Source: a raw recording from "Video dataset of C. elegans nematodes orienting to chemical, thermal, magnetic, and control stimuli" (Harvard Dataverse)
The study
The authors film groups of wild-type (N2) day-1 adult worms, nominally 20-30, placed together in a droplet at the centre of a 10 cm square of agar, to compare behaviour in chemical, thermal, magnetic and control conditions.

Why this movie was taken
It is one of many repeat assays, one movie each. It is a control for the magnetic assay: the coils carry the same current as for a 0.65 gauss field but antiparallel, giving no net field, only any heat or electrical disturbance. Greyscale USB microscope view with no fluorescent marker; worms are small bright curves that merge when clumped and may leave or re-enter view. About the central 36 mm is seen, roughly 56 µm/pixel (inferred). 360 frames, 5 s apart, 0 to 29 min 55 s (inferred; no timestamps). Worms can leave the droplet only once it is absorbed, at an unrecorded time. Undulations are not resolved. Light smoothing, blurred-copy subtraction and 70% dimming of static background also dim worms that stay put and leave dark halos around clumps. Fixed marks are of unknown meaning. Assays were randomly rotated.

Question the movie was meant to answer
How do worms move and distribute over time from the centre when the coils carry current but make no net field, and is there any directional preference?

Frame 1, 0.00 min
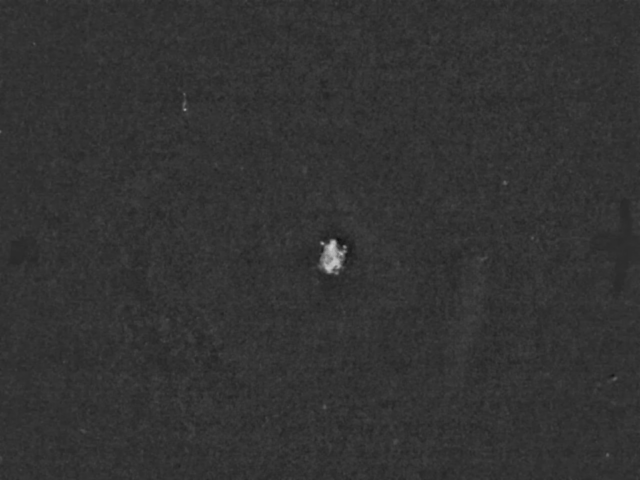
The animals are a group of wild-type day-1 adult hermaphrodites, nominally 20-30 and each about 1 mm long, confined at the start point. On agar a worm lies on its side and crawls by passing dorsoventral bends along its body, as motor neurons contract muscle on one side and relax the other, while a thin water film presses it to the surface. In other work, worms off food first search locally with many reversals and turns, then make longer runs; sensory neurons steer them by biasing turn rate or curving the path. With opposed coil currents there is no net field to follow, so this assay probes undirected dispersal plus any response to heat or electrical disturbance.

At present the worms have not dispersed: they form one clump roughly 1.5 by 2 mm, no more than about two body lengths across, too tangled to count. Small projections at its edge are probably heads or tails. Surface tension of the droplet probably still holds them, though a single frame cannot separate that from worms simply clinging together or not yet moving off. The few specks elsewhere cannot be called worms until they move, and no directional preference can be judged yet.

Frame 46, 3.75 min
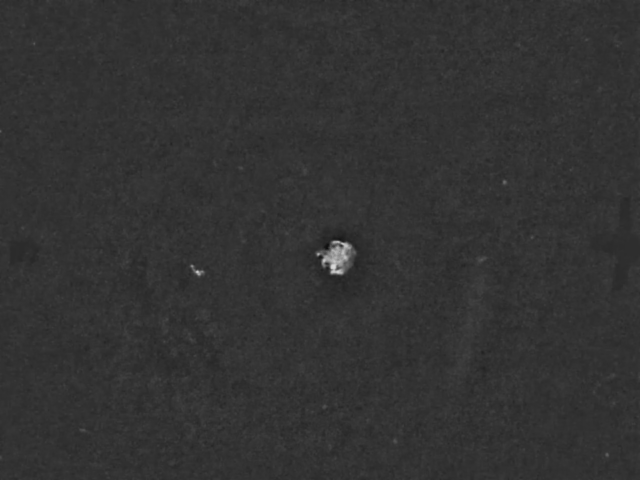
The clumped worms are active but still confined. Bodies reach out from the edge, one by about half a body length or more near 0.67 min, yet none is seen to break free. The group only becomes rounder, about 2 mm across, with an end or two still poking from its margin. Pushing out and falling back fits worms thrashing against the surface tension of an unabsorbed droplet better than worms not yet moving, though mutual clinging remains possible.

One "speck" from my earlier note is in fact a worm, already outside at the start. It travels roughly 10 mm in 2.5 min, a net 60-70 µm/s, but its path is nearer 13 mm because it slows and briefly doubles back near 0.5 and 1.1 min. It then gains almost no ground until about 3.2 min while sharply bent, and next heads toward the clump, covering about 3 mm in 35 s. This fits reversals and deep turns punctuating short runs, probably the spontaneous reorientation known in worms off food, though neither manoeuvre is resolved. A single track, apparently outside the droplet from the start, shows no directional preference.

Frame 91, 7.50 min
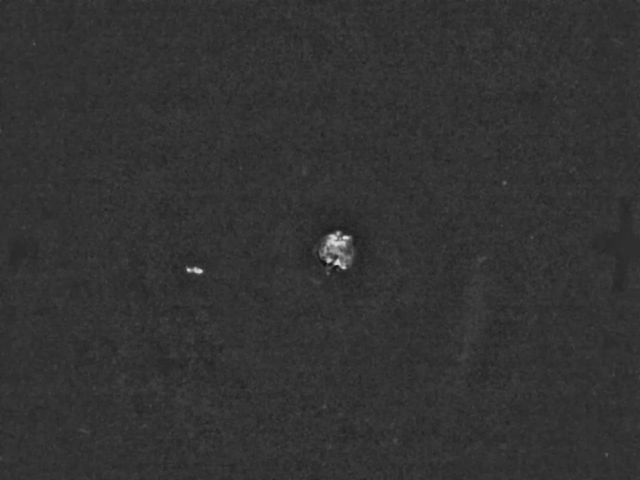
The clumped worms remain active but confined at 7.5 min: none is seen to escape. Several ends push out together around 5.67 min, making the margin ragged, yet by 6.25 min the group is compact again, still about 2 mm across. This repeated reaching and recoil still fits surface tension of unabsorbed liquid, though mutual clinging is not excluded.

The free worm, assuming it is the same animal throughout, first goes back along the last 2-3 mm of its own track, at up to about 260 µm/s, as a reversal or a full turn-around would produce. It continues away from the clump, ending about 6 mm out by 5 min, then crawls back and forth with little net progress until 5.67 min. It returns, fastest between 6.25 and 6.83 min at roughly 160 µm/s, lingers about 6 mm short of the clump, and turns away. It ends almost where it began after roughly 25 mm of travel. Such doubling back resembles local search known in worms off food, in which interneuron circuits trigger frequent reversals and turns; here the body posture during them is unresolved. Its turning away offers no sign of sustained attraction to the group, and one looping track shows no directional preference.

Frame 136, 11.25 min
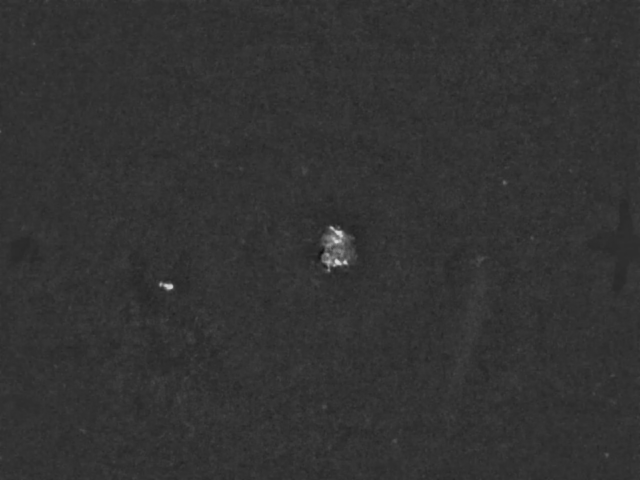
The clumped worms are still held together at 11.25 min. Ends keep protruding and the outline shifts, but no animal is seen to separate and the group stays roughly 2 mm across. The continued reshaping shows active bodies; the cause of confinement remains unproven, with unabsorbed liquid still the likeliest barrier.

The free worm, if the same animal, crawls more than 20 mm yet finishes only about 2 mm from its starting position. It runs outward and curves toward the clump's side, nearly retraces its heading after 8.75 min, then makes two more sharp changes. At 10.00 and 10.67 min its body is compact as its course changes, which supports deep, omega-like bends, probably driven by head and body motor circuits, though the full manoeuvre is unresolved. Along its path it crawls at roughly 130-160 µm/s until 10.00 min and 90-100 µm/s afterwards, and doubling back cuts the last of this to a net 50 µm/s or so. Mobility is thus intact, while frequent reorientation prevents dispersal; this one animal, 6-10 mm from the clump, reveals no consistent heading.

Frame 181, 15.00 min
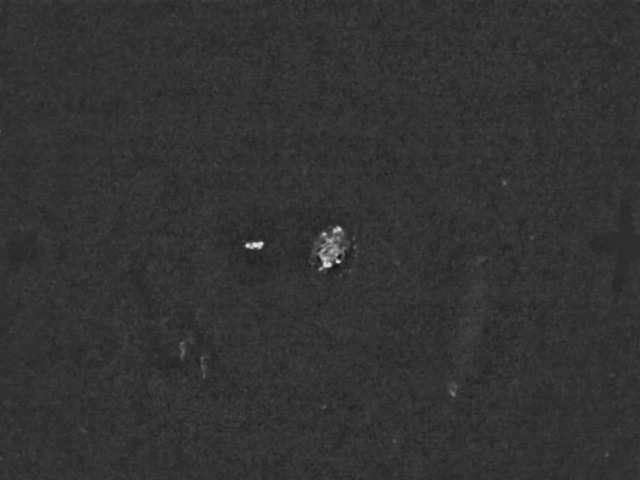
Worms are now beginning to escape the clump, one or two at a time. Two detach within seconds of each other, between 12.25 and 12.42 min, and lie about 3 and 4 mm from its centre by 12.50 min. Two more leave on the opposite side, at about 13.4 and 14.8 min. The escapees cover ground at roughly 150-230 µm/s, so their locomotor circuits were working and something had been holding them. This strengthens the droplet explanation: as the water soaks in, surface tension probably loses its grip, and a thin film lets bends push against agar. Most worms still remain, and gaps now show between bodies, so residual liquid or mutual clinging may be delaying them.

One escapee runs outward and leaves view soon after 13.92 min; another zigzags within view. The original free worm stays local, and the third escapee crawls straight to it. The two bodies overlap at about 14.2 min, separate within 10 s, and overlap again near 14.8 min before parting, so contact does not bind worms that are out of the liquid. With early departures toward opposite sides and so few animals, no directional preference emerges.

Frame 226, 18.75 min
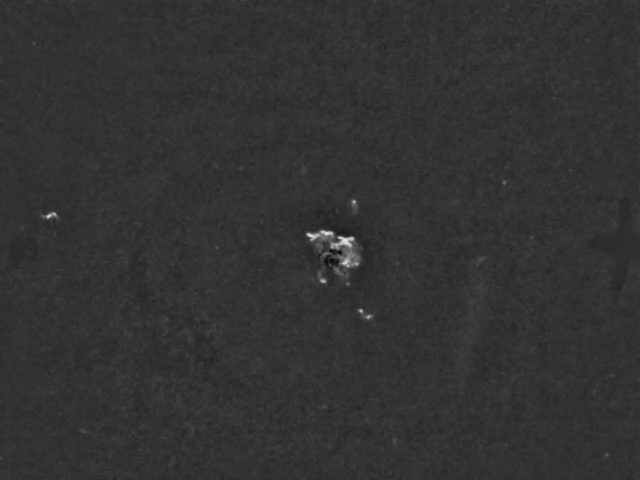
The worms are loosening their hold on one another, but a mass escape has not begun. The clump widens from about 2-2.5 mm to 3 mm, and bodies splay from its edge by 18.17 min. This fits a shrinking droplet that constrains them less, although capillary forces in the remaining film probably still pull wet bodies together. The dark gaps inside may be partly a filtering effect, so they do not prove empty space.

Visible free worms rise from about four to six by 17.50 min, then fall to three by 18.75 min. The rise mixes escape with return: one worm crawls in from beyond the edge of view at 16.50 min, and another leaves the clump at about 17.0 min. The fall mixes both as well, since one worm approaches and merges with the clump by 18.08 min and another leaves view at about 18.6 min. Free worms crawl vigorously, typically near 170 µm/s between successive frames. Leaving the clump is therefore reversible, and returning bodies can be drawn into it again, as looping search and a residual wet film would allow.

More free worms appear on one side, but these few, repeatedly sampled animals do not establish a directional preference.

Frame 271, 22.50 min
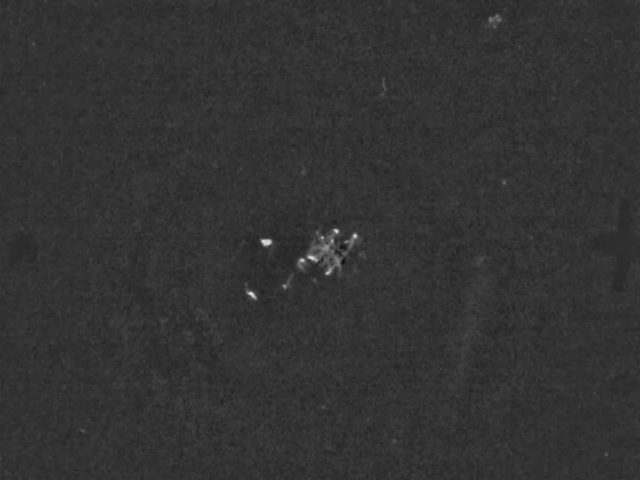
The clumped worms are becoming less tightly packed, but they still leave in a trickle. At about 19.0 min the group pulls apart into two lobes and several bodies step off its edge, yet by 19.58 min most have closed up again into one compact mass. It elongates at 20.00 min, and by 22.50 min thin, separate bodies fan out from a core about 3 mm across, with one worm peeling off and two more 3-5 mm out on the same side. Thinning water probably frees outer bodies first while capillary films still bridge the inner ones. Social attraction is a weaker explanation, because N2 carries the derived npr-1 allele that makes worms solitary rather than grouped, although that was shown on bacterial lawns (PMC6224195).

Free worms number only three to six at any time, partly because at least four leave view and two others enter. One escapee, free by about 19.75 min, runs almost straight for about 19 mm in 85 s, near 230 µm/s, and out of view at about 21.2 min. That is the kind of long run known after local search, but others still loop near the clump, so one animal cannot establish a switch. Free animals appear on several sides of the clump, giving no directional preference.

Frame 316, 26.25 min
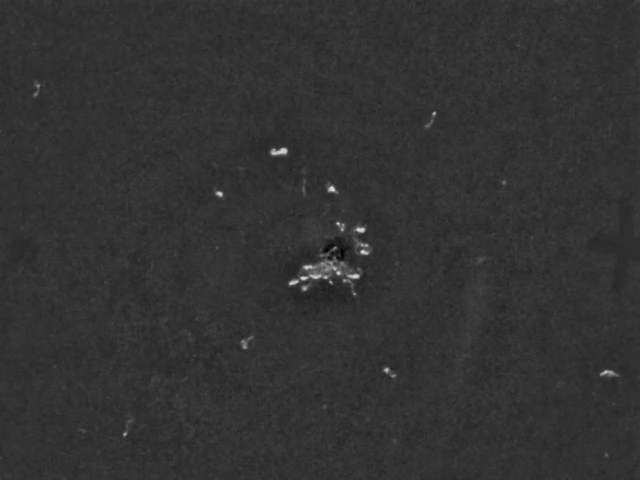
The worms are now leaving in numbers, though many come back. Visible free animals rise from about four or five to seven by 23.17 min and about nine by 23.5 min, sag to five or six by 24.5 min as at least two turn inward and rejoin the clump, then climb to around ten. The clump itself breaks into small groups and spreads over more than 4 mm. Thinning liquid has probably weakened the capillary hold enough for body bends to gain traction on agar, without any necessary change in locomotor drive.

Most remaining worms lie in a band beside the original core by 26.25 min, perhaps along residual liquid or simply meeting on the way out. The dark patch behind them is where they had long sat, likely a filtering trace of their former position.

Free worms are not all running outward: one about 10 mm out gains about 2 mm more, nearly stalls around 25.3 min, then crawls back some 4 mm, so reorientation rather than a long pause keeps it in place. Outward crossings lean to one side during these minutes, but the same animals cross repeatedly, and by 26.25 min free animals lie in every quadrant. Together with the return traffic this still fits undirected dispersal; the band's offset is not evidence of a heading, since its members may share one physical constraint.

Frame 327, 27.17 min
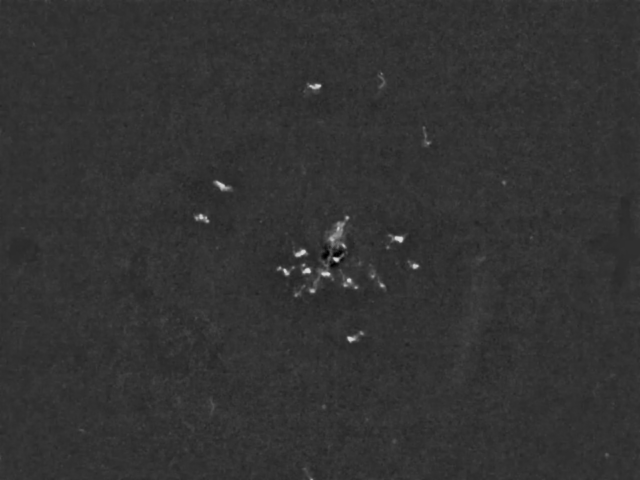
The clump is coming apart into individual crawlers. The band beside the old core dissolves within about 25 s, making it more likely a passing arrangement than a lasting liquid barrier. By 27.17 min separate worms fan out over roughly 8 mm, and only a small core and a bundle of aligned bodies about 2 mm long still cling together, probably through residual water films. Most bodies now appear to have enough traction to crawl.

Worms already free move briskly. One track passes several millimetres from the group at nearly 200 µm/s without joining it, giving no sign of attraction. Two others head outward on one side while a neighbour bends back by 27.17 min, so runs and reorientations coexist. At least four worms crawl out past different edges of view and one comes in, so the visible count understates dispersal.

Headings diverge around the core. More worms lie on one side nearby, but others run outward elsewhere, so this still looks like undirected spreading.

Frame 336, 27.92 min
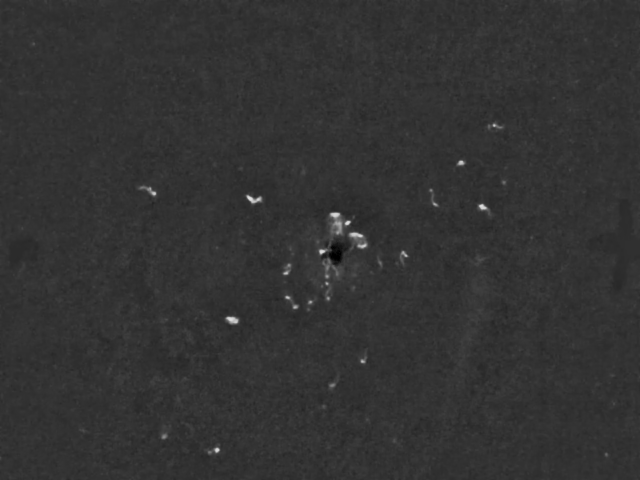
The worms keep dispersing as individuals. Those more than about 5 mm from the core rise from seven or eight to roughly eleven, although at least one crawls out of view. The centre of the old core is nearly clear, its darkness probably a filtering trace, but many bodies still lie within about 3 mm of it. Near it, a bundle of aligned bodies stays put while others peel off around it, so residual water films probably still hold that last group.

Fast crawling and outward progress are separate matters here. One probable track sweeps a broad arc of about 11 mm in 45 s, near 240 µm/s, yet ends about 7 mm from the core, hardly farther out or in than it began. Such curving suggests a sustained steering bias in the head and neck bends rather than a reversal, though undulations are unresolved.

Another worm runs outward about 8 mm at nearly 200 µm/s. Four worms now share that outer sector. One follows the first runner's general route roughly 20 s later, another swings in from a sideways course, and the last is probably an animal already outside that turned inward as the runner passed it. Their grouping alone is not evidence of a common cue.

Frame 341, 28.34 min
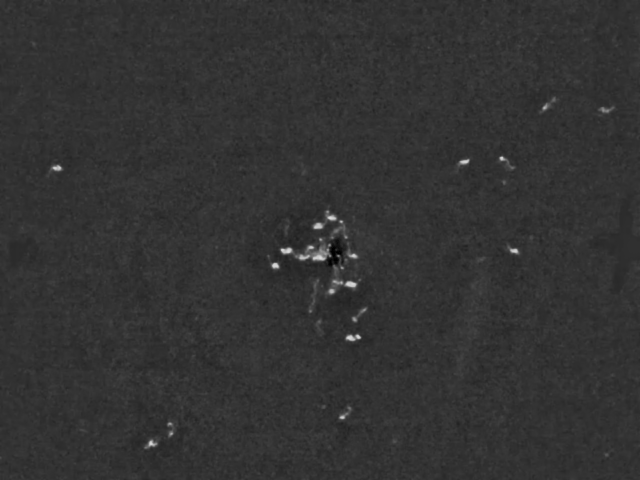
A bundle of aligned worms comes apart between 28.09 and 28.17 min, probably as its water film loses capillary grip. The freed bodies have so far spread only a few millimetres, and worms still cross and ring the old core. Overall spread barely grows, because at least two free worms curve back toward the centre while others run out; about nine or ten lie beyond 5 mm, against eleven before.

Three tracks run outward at roughly 235-270 µm/s, and a fourth at a net 185 or so, all through the same outer sector. Their paths overlap only in part. The leader's line lies nearly a body length from the next worm's, and the third worm meets that second path for only 2 mm or so before bending away. The last arrival keeps to the second worm's path within about 0.2 mm so far, some 20-25 s behind. A groove or wet trail could produce that, but so could chance where many worms leave one point. Another worm runs about 5 mm outward on the opposite side, and two linger close together elsewhere, so this field of perhaps non-independent worms does not establish a population-wide preference.

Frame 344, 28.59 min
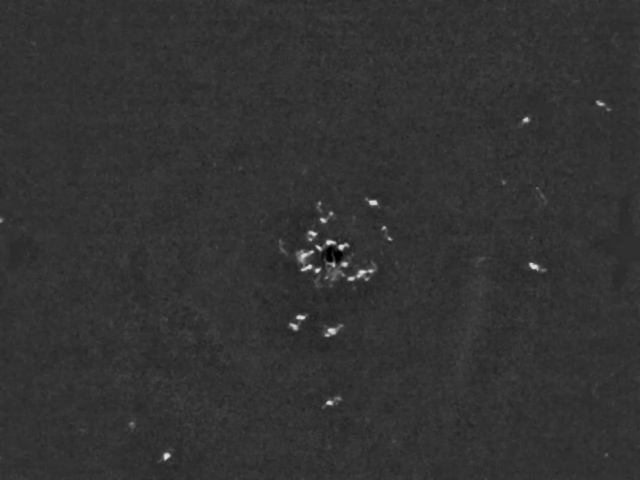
Most worms still circulate near the old start point, while those already outside disperse. A line of bodies beside the core persists or re-forms until 28.50 min, then gives way by 28.59 min to a loose ring of short, separate bodies within about 3-4 mm. Residual water or simple crossing of paths could hold worms side by side briefly. The ring fits animals only just released and turning as they set off, though turns are only partly resolved; it need not mean local search, which in other work lasts about 15 min after leaving food (PMC4358340), and these worms had been in the assay for nearly twice that.

Outside, one worm disappears at the edge of view while another reaches the opposite edge at nearly 300 µm/s. Along the shared route, one worm keeps arriving almost where another was about 20 s earlier, and a second heads for the edge behind the vanished leader. A third veers away. One such close pair is no more than chance could give among worms radiating from one centre, so a trail or groove is possible but unsupported. Near the core two worms converge, while two farther out separate. Such mixed headings still give no population-wide preference.

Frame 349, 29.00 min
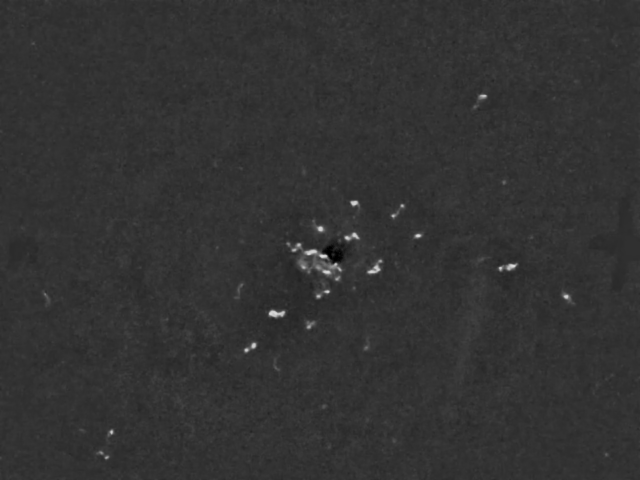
The worms are still mobile, but turning back now offsets much of the outward movement: about nine or ten lie beyond 5 mm, against roughly eight before. Several probable tracks change from outward to inward. One follower on the shared route sweeps a smooth arc at about 240 µm/s and returns toward the centre after its leader leaves view, which weakens the trail explanation. Another runs out, then doubles back within about 10 s, probably by a reversal or deep turn. The worm at the opposite edge also comes back inward, so reaching the edge was not a final departure. These fit two modes known off food, gradual steering and abrupt reorientation.

Around the core, a line of bodies breaks up while a tangle gathers along one side, still only 3–4 mm across. Shifting membership suggests crossing paths and perhaps residual film, rather than fixed trapping. Below it, three worms creep outward while a fourth runs inward. Headings remain mixed, showing no shared preference.

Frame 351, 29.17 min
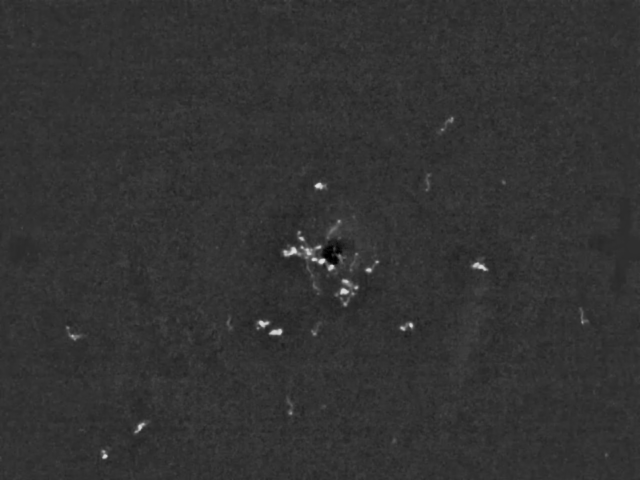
The worms are splitting their effort between leaving and circling back, so the group spreads only slowly: about twelve now lie beyond 5 mm, against about ten 10 s ago. Five of the outer animals move inward or curve back, from several sides, most at roughly 160–270 µm/s, while about as many move outward. Two of these pass side by side on opposite headings without either visibly stopping, so contact, if any, does not halt crawling. With no net field, and apparently no food, to bias turning, this mixture fits an undirected walk from a shared start, and it shows no shared direction.

The tangle beside the core opens into thin, looped bodies, then regroups as two clusters about 2–3 mm apart. Such rapid change of partners suggests the worms are mainly crossing paths, with perhaps a weak pull from leftover water films. One body crosses the dark centre at 29.09 min, which supports reading it as a filtering trace that does not stop worms from entering.

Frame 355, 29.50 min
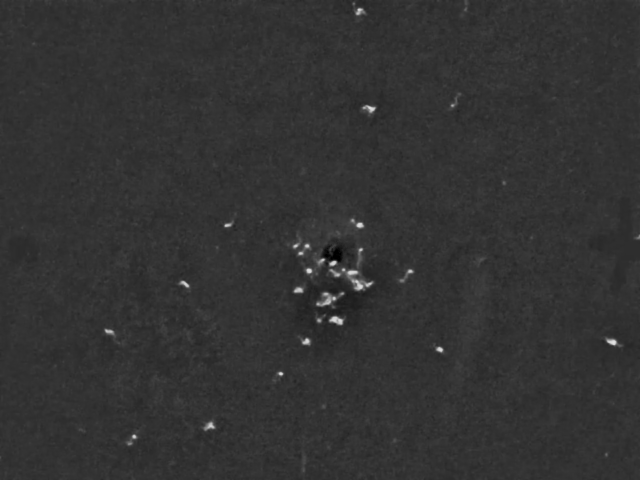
The worms are still reorienting as much as they are leaving. About 14 animals now lie beyond 5 mm, against 12 or so, but part of that rise comes from return: one worm enters from beyond the field's edge and another two appear at the margins, so earlier disappearances were not all lasting departures.

Individual tracks show two ways of changing course. One worm heading inward bends smoothly and sweeps sideways past the core, consistent with biased head and neck bends, while another running outward passes within about 1 mm without stopping. Two others advance inward for about 10 s, then back up and stall, probably through reversals, though the undulations are unresolved. One worm closes on the core at about 210 µm/s as others run out on several sides.

Beside the core, the left tangle opens and bodies collect on the opposite, lower side. Their membership keeps changing, so crossing paths, with perhaps weak film capillarity, explains them better than fixed trapping. Opposed headings still show no shared preference.

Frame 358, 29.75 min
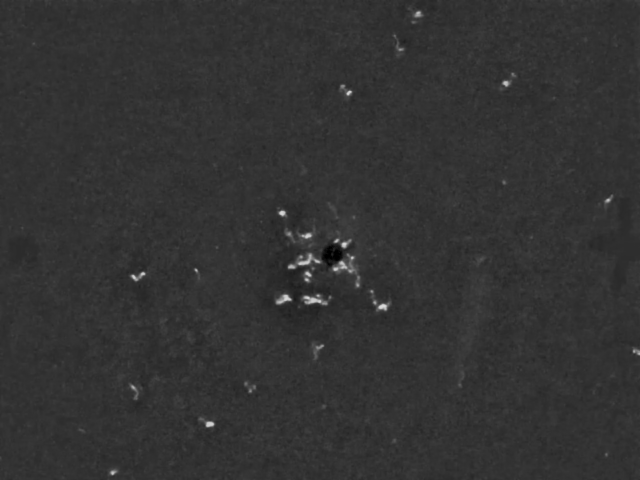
The worms are spreading in every direction but barely as a group: about 14 still lie beyond 5 mm. One outer worm runs outward at roughly 210 µm/s while another leaves at the opposite bottom margin. The one that had re-entered from the side edge turns to run sideways, at a similar distance from the core. Two near the far margin approach on roughly opposite headings and close from about 6 to 2 mm apart without either stopping.

Reorientation continues too. One worm advances inward briefly, then doubles back and runs out, probably after a reversal; another bends smoothly, consistent with head and neck steering. One outer worm hardly moves for 15 s, so pauses also slow dispersal.

Beside the core, a tangle flattens into a line of bodies that keeps its place for about 10 s. That gives residual-film capillarity somewhat more weight than my last note did, though membership is unresolved. Worms outside occupy several sides with conflicting headings, still showing no shared preference.

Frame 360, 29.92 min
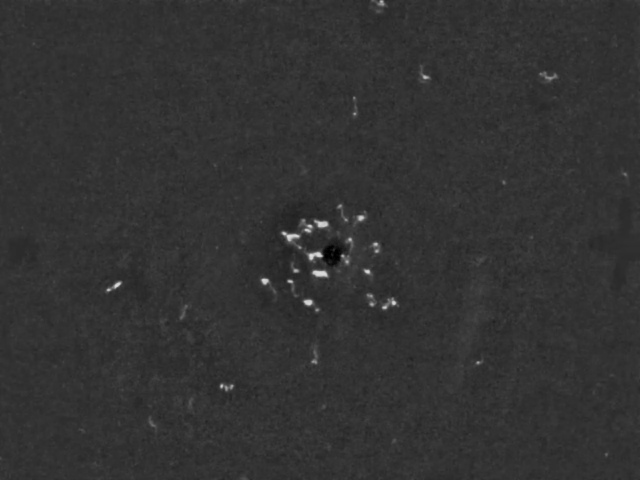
The worms end the recording mid-dispersal, free to crawl but many still near their start. The line beside the core breaks within about 5 s, and by 29.92 min short, mostly separate bodies ring the old core over roughly 6–7 mm, with more on its previously sparse side. That reverses the extra weight I gave capillarity: residual film now seems too weak to hold most animals, though a few still lie side by side and two or so linger farther out.

About 12 worms remain beyond 5 mm, down from 14, because two slip past the edge of view. The two approaching near the margin pass and separate to nearly 5 mm at about 220 µm/s, showing no lasting attraction. One of these turns inward, others run outward or sideways at roughly 130–230 µm/s, and one barely advances.

Outer worms occupy several sides with conflicting headings. Free worms now run fairly straight, with sharp turns well under once a minute each, so the limited spread owes most to late release, probably from the droplet, and to long curves and occasional doubling back that carry many worms inward again. Since 26.25 min I find 19 outward and 14 inward crossings of a 6 mm circle, spread around it, so no clear directional preference appears in this single control group.

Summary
Worms crawl by passing dorsoventral body bends along a thin water film, and they steer by gradual curving or by abrupt reversals and turns. From 0 to about 12 min the group stayed active but held in a clump about 2 mm across, probably by the surface tension of unabsorbed liquid. One worm already outside looped locally, typically near 115 µm/s between frames and sharply turning about once a minute. Escape began between 12.25 and 12.42 min and remained a trickle past 22.50 min, as the clump loosened to about 3 mm. Leaving was reversible: the clump split into two lobes near 19.0 min and closed again, and free worms rejoined it at about 18.1 and 24.2 min. From 23 to 27 min worms left in numbers and the clump broke into individual crawlers, probably as thinning water lost its capillary grip and bends gained traction. In the last minutes free animals crawled at a typical 190 µm/s, mostly in fairly straight or gently curving paths, yet many headed back inward. At 29.92 min about 12 visible worms lay beyond 5 mm, while many still ringed the start point.

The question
The movie answers this partly. It shows how worms spread: confined at 0.00 min, leaving one or two at a time around 15.00 min, fanning out at 27.17 min, and occupying several sides with conflicting headings at 29.00 and 29.92 min. Over the whole movie, free worms crossed a 6 mm circle outward about 42 times and inward about 28 times. The outward crossings showed no significant bias (mean vector 0.22, p about 0.14), and those after 26.25 min none at all (0.12). A lean to one side between 22.5 and 26.25 min rests on a few worms crossing repeatedly and did not last. I see no clear directional preference. Late release leaves only a few minutes of group dispersal, at least a dozen exits and nine entries cross the edge of view, and the same animals are counted repeatedly, so a weak bias could go undetected. One group also cannot separate an effect of coil heat or electrical disturbance from none; that needs pooled repeats, headings scored per worm and a no-current comparison.

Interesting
1. Several worms ran outward through one sector around 28.34 min, one keeping within about 0.2 mm of another's path some 20 s behind. With random rotation of all outward paths, one such pair arises by chance often enough (p about 0.26), so following a trail or groove is unproven. Test by tracking at higher resolution and replaying a leader's path on fresh or rotated agar.

2. Release changed from a trickle to a breakup after about 23 min. This could reflect a film-thickness threshold, with departing bodies helping to free others. I am fairly sure of the timing, less of the cause; in another sham-current assay of the set the clump had already opened by about 10 min, yet worms still lay at the centre at 30 min, so timing varies and slow clearing is not peculiar to this plate. Test by varying droplet volume and humidity while imaging the liquid edge, and by releasing single worms.

3. Freed worms were faster and straighter than the early lone worm. At the same 5 s spacing the median was about 115 µm/s for that worm, 165 for all free worms from 12.5 to 18.75 min, and 190-205 afterwards, with no further rise at the end. Straightness over 30 s rose from about 0.65 to above 0.8. This agrees with turning declining about 15 min after food is lost in other work (PMC4358340), though that decline may be gradual rather than a switch (PMC12310198). Confidence is moderate for the difference and low for the cause, because the early sample is one animal. Test by tracking individuals from timed, dry release.

